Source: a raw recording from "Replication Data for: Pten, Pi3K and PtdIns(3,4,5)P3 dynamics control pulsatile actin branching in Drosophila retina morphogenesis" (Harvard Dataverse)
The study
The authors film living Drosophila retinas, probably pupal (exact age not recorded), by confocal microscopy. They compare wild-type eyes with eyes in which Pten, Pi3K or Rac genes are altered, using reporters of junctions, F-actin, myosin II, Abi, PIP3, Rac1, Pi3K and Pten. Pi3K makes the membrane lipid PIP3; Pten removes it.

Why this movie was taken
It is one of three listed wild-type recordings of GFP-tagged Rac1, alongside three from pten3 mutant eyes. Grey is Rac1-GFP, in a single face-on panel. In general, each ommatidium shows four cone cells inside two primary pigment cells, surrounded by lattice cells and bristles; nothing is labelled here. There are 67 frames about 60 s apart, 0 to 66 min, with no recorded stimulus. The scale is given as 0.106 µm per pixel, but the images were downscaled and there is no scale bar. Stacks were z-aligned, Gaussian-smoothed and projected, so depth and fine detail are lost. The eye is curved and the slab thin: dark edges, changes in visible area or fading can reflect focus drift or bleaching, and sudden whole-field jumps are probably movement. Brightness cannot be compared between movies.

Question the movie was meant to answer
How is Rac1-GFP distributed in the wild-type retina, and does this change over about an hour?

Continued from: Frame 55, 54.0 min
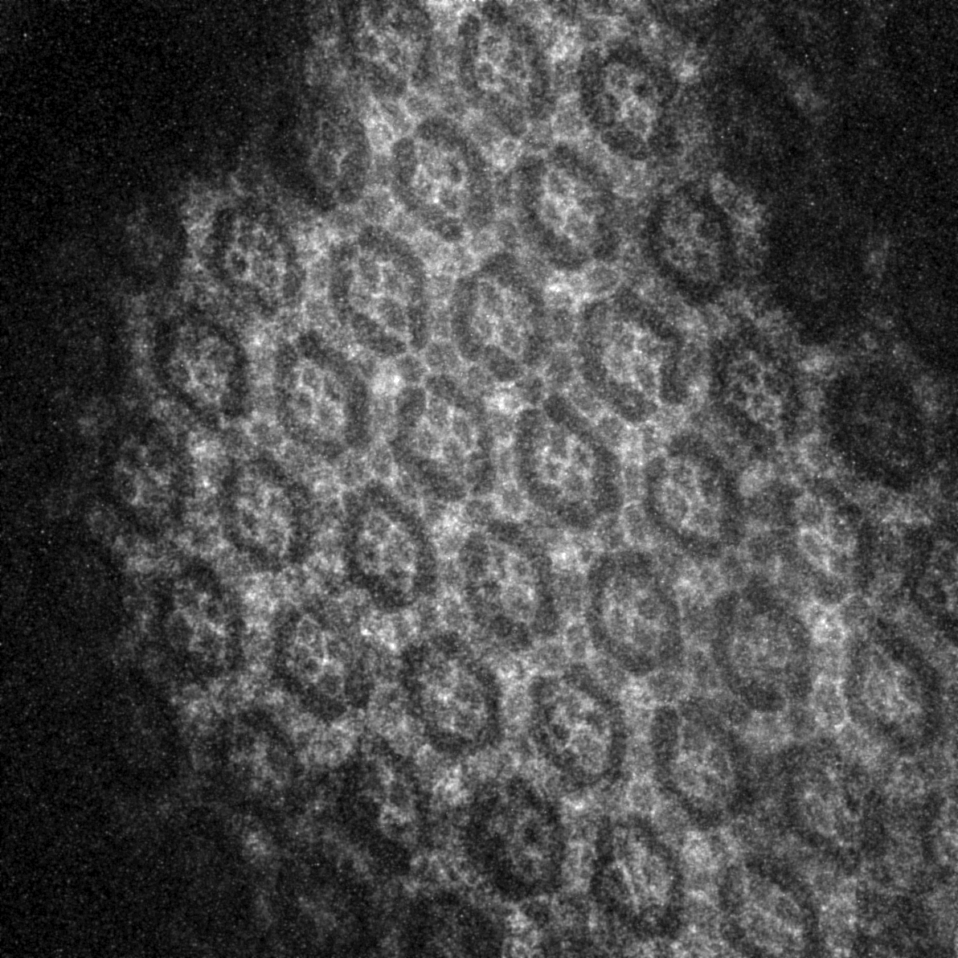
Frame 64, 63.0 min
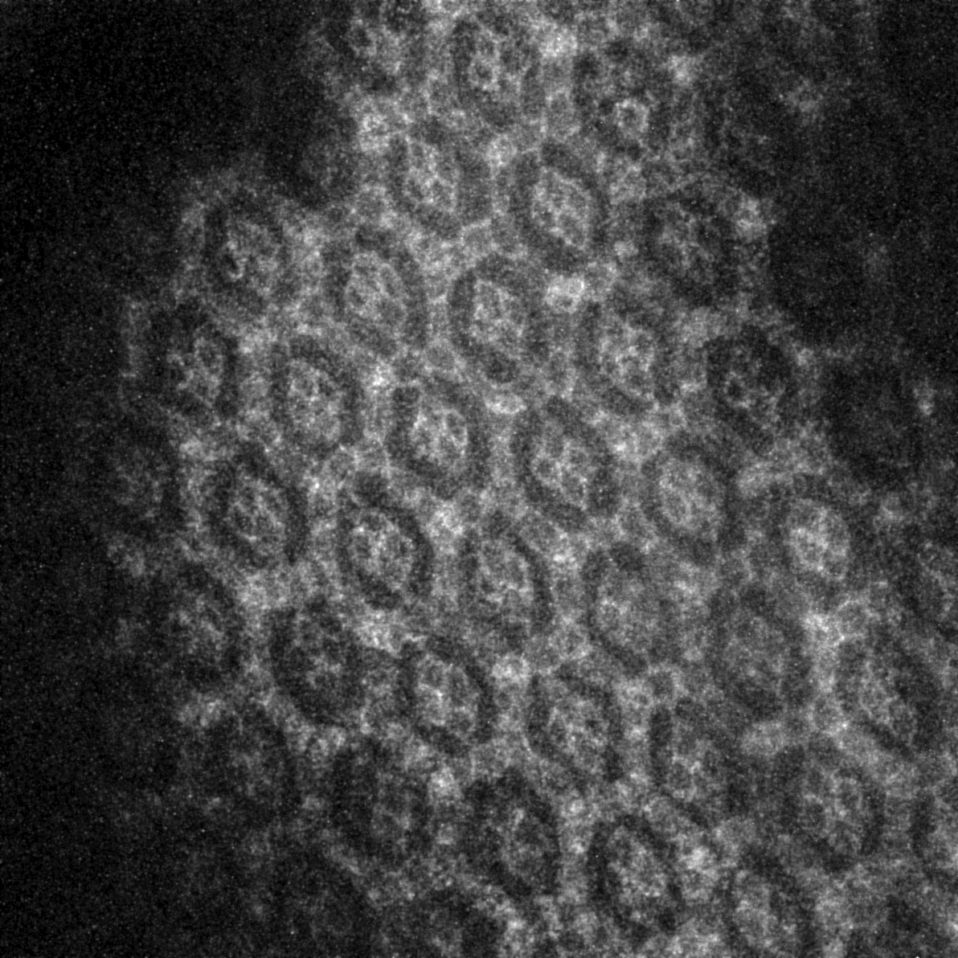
Wild-type cells keep the same Rac1 distribution through 63 minutes: cone-cell contacts enriched, primary pigment cells poor, lattice uneven. The change worth weighing is in one ommatidium toward the lower flank. Its cone cells carried a bright branched contact at 54 minutes, were dull by 56, partly regained the branches at 58, and were dull again from 60 to 63, while the Rac1-rich lattice patch beside it persisted. Cone cells could be releasing Rac1 from those contacts. However, the outer neighbours' cores also fade by 60 to 62 minutes, so cone contacts leaving the imaged slab on this curved flank is the likelier explanation.

At the opposite end, an ommatidium now shows a small Rac1-rich ring within its core in place of the branched figure. This could be the outline of one cone cell at another depth, or Rac1 gathered around its border; one late appearance cannot decide. I can follow no neighbour exchange.

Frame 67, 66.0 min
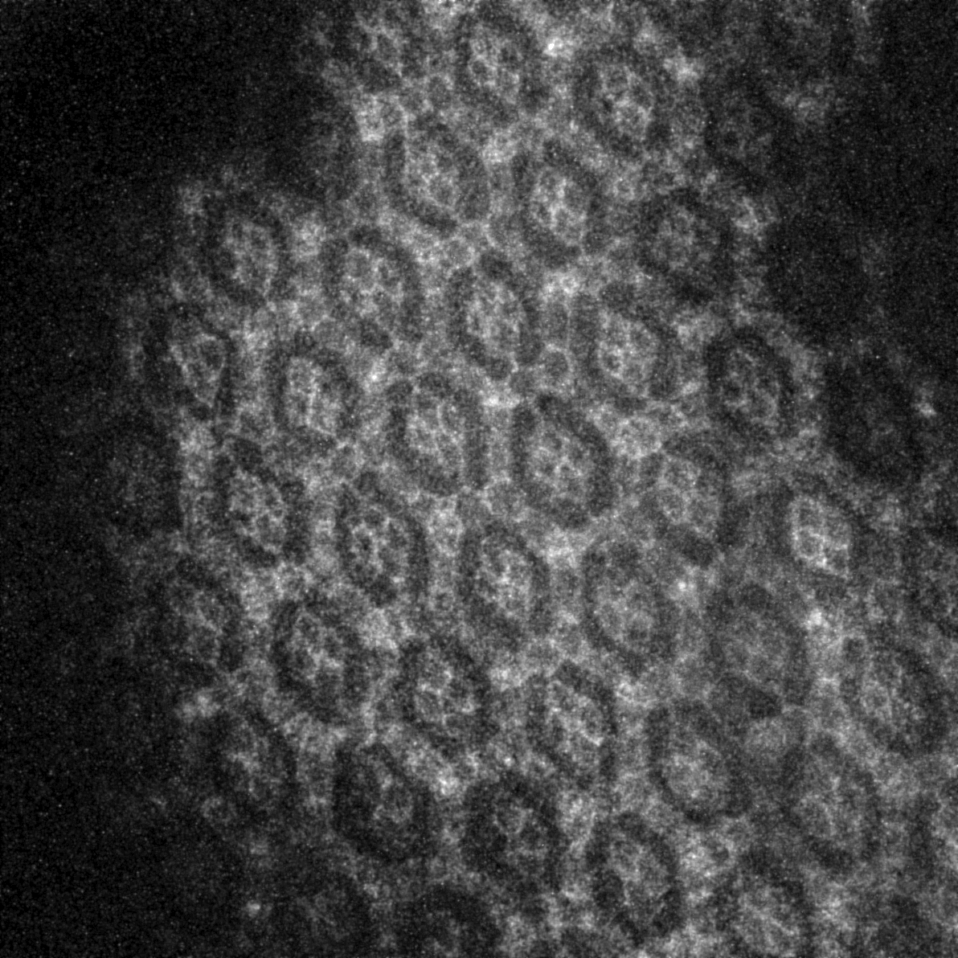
Cone cells regain the usual branched pattern of Rac1 where it had looked altered. The small ring in the ommatidium at the upper end has given way to branched contacts by 66 minutes. Similar rings appear briefly in two lower ommatidia at 65 minutes and soften a minute later. They are therefore more likely outlines of single cone cells at a passing depth than lasting Rac1 accumulation. On the lower flank, another ommatidium's cone contacts, indistinct at 63 minutes, are clearly branched by 66, again without neighbour exchange that I can follow.

One bright lattice patch between central ommatidia persists through 65 minutes and dims slightly at 66, too late to separate Rac1 dispersal from focus.

Over the hour, wild-type cells keep Rac1 high at cone contacts, low in primary pigment cells and highest in the lattice at the probable bristle corners. Central signal has fallen by about a third, but the contrasts between cell types have barely changed, so the loss is shared rather than a redistribution. Meanwhile the ommatidia have moved about 3% farther apart along both axes. This steady distribution is compatible with rapid molecular exchange, and says nothing direct about Rac1 activity or its control by PIP3.

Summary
Each ommatidium is a team of cells: cone cells inside two primary pigment cells, embedded in a shared lattice. Rac1, when active, drives branched actin through SCAR/WAVE and Arp2/3; in other work, PIP3 helps recruit its activators. Rac1-GFP reports only where the protein is. From 0 to 66 min, cone cells kept Rac1 along their mutual contacts, primary pigment cells stayed poor in it, and lattice cells held it diffusely, at borders and in bright patches. The patches occupy nearly every second lattice corner, as bristle groups do. Cone cells showed no neighbour exchange I could follow, but at one dull corner two lattice cells changed from side by side to stacked between about 20 and 40 min, and the ommatidia moved about 3% farther apart along both axes. Local changes in Rac1 were brief: one patch looked tighter and brighter at 26 to 27 min and reverted by 28. Central signal fell by about a third, a tenth of it in one step at 27 min when the tissue shifted in the slab; bleaching and depth plausibly explain this, but slow loss of Rac1 cannot be excluded.

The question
Wild-type retinas distribute Rac1 by cell type: enriched at cone-cell contacts, low in primary pigment cells and abundant but uneven in the lattice. The frames at 0, 23, 54 and 66 min all show this, so the movie answers the spatial question fairly clearly at this resolution. It also shows no sustained redistribution: although everything dims, lattice patches stand out from the duller corners as much at the end as at the start, and the contrasts of primary pigment cells and ommatidial cores with the lattice change by only a few per cent. Small or fast exchanges would be missed. Cone-contact flicker in central ommatidia is no larger than image noise, and the bigger changes at the margins go with movement through the slab. The movie does not show Rac1 activity or its dependence on PIP3.

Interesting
Rac1-rich patches mark alternate lattice corners, with duller corners, probably tertiary pigment niches, between them. In other work bristle groups take these positions (PMC2737617), so they are very probably bristle groups, perhaps with more Rac1 or more stacked membrane. Position is well supported; identity lacks a marker. A bristle-lineage marker such as Cut, with junctions labelled, would test it.

The lattice remodels without a visible Rac1 burst: two cells re-stack at one dull corner, and several such corners still hold more than one cell, suggesting an unfinished lattice. Rac1 may help contacts lengthen here, but this is a guess. Junction and Abi or F-actin markers, filmed with Rac1, would show whether protrusion precedes the shift.

Primary pigment cells look Rac1-poor throughout. Their collars keep nearly the same area relative to the tissue between 0 and 23 min, so selective spreading is not supported. The slow spreading of the whole field, also seen in two other wild-type recordings, probably reflects apical growth, with moderate confidence because the eye is curved. Full z-stacks with a uniform membrane marker would separate low Rac1 from depth and measure true apical area.

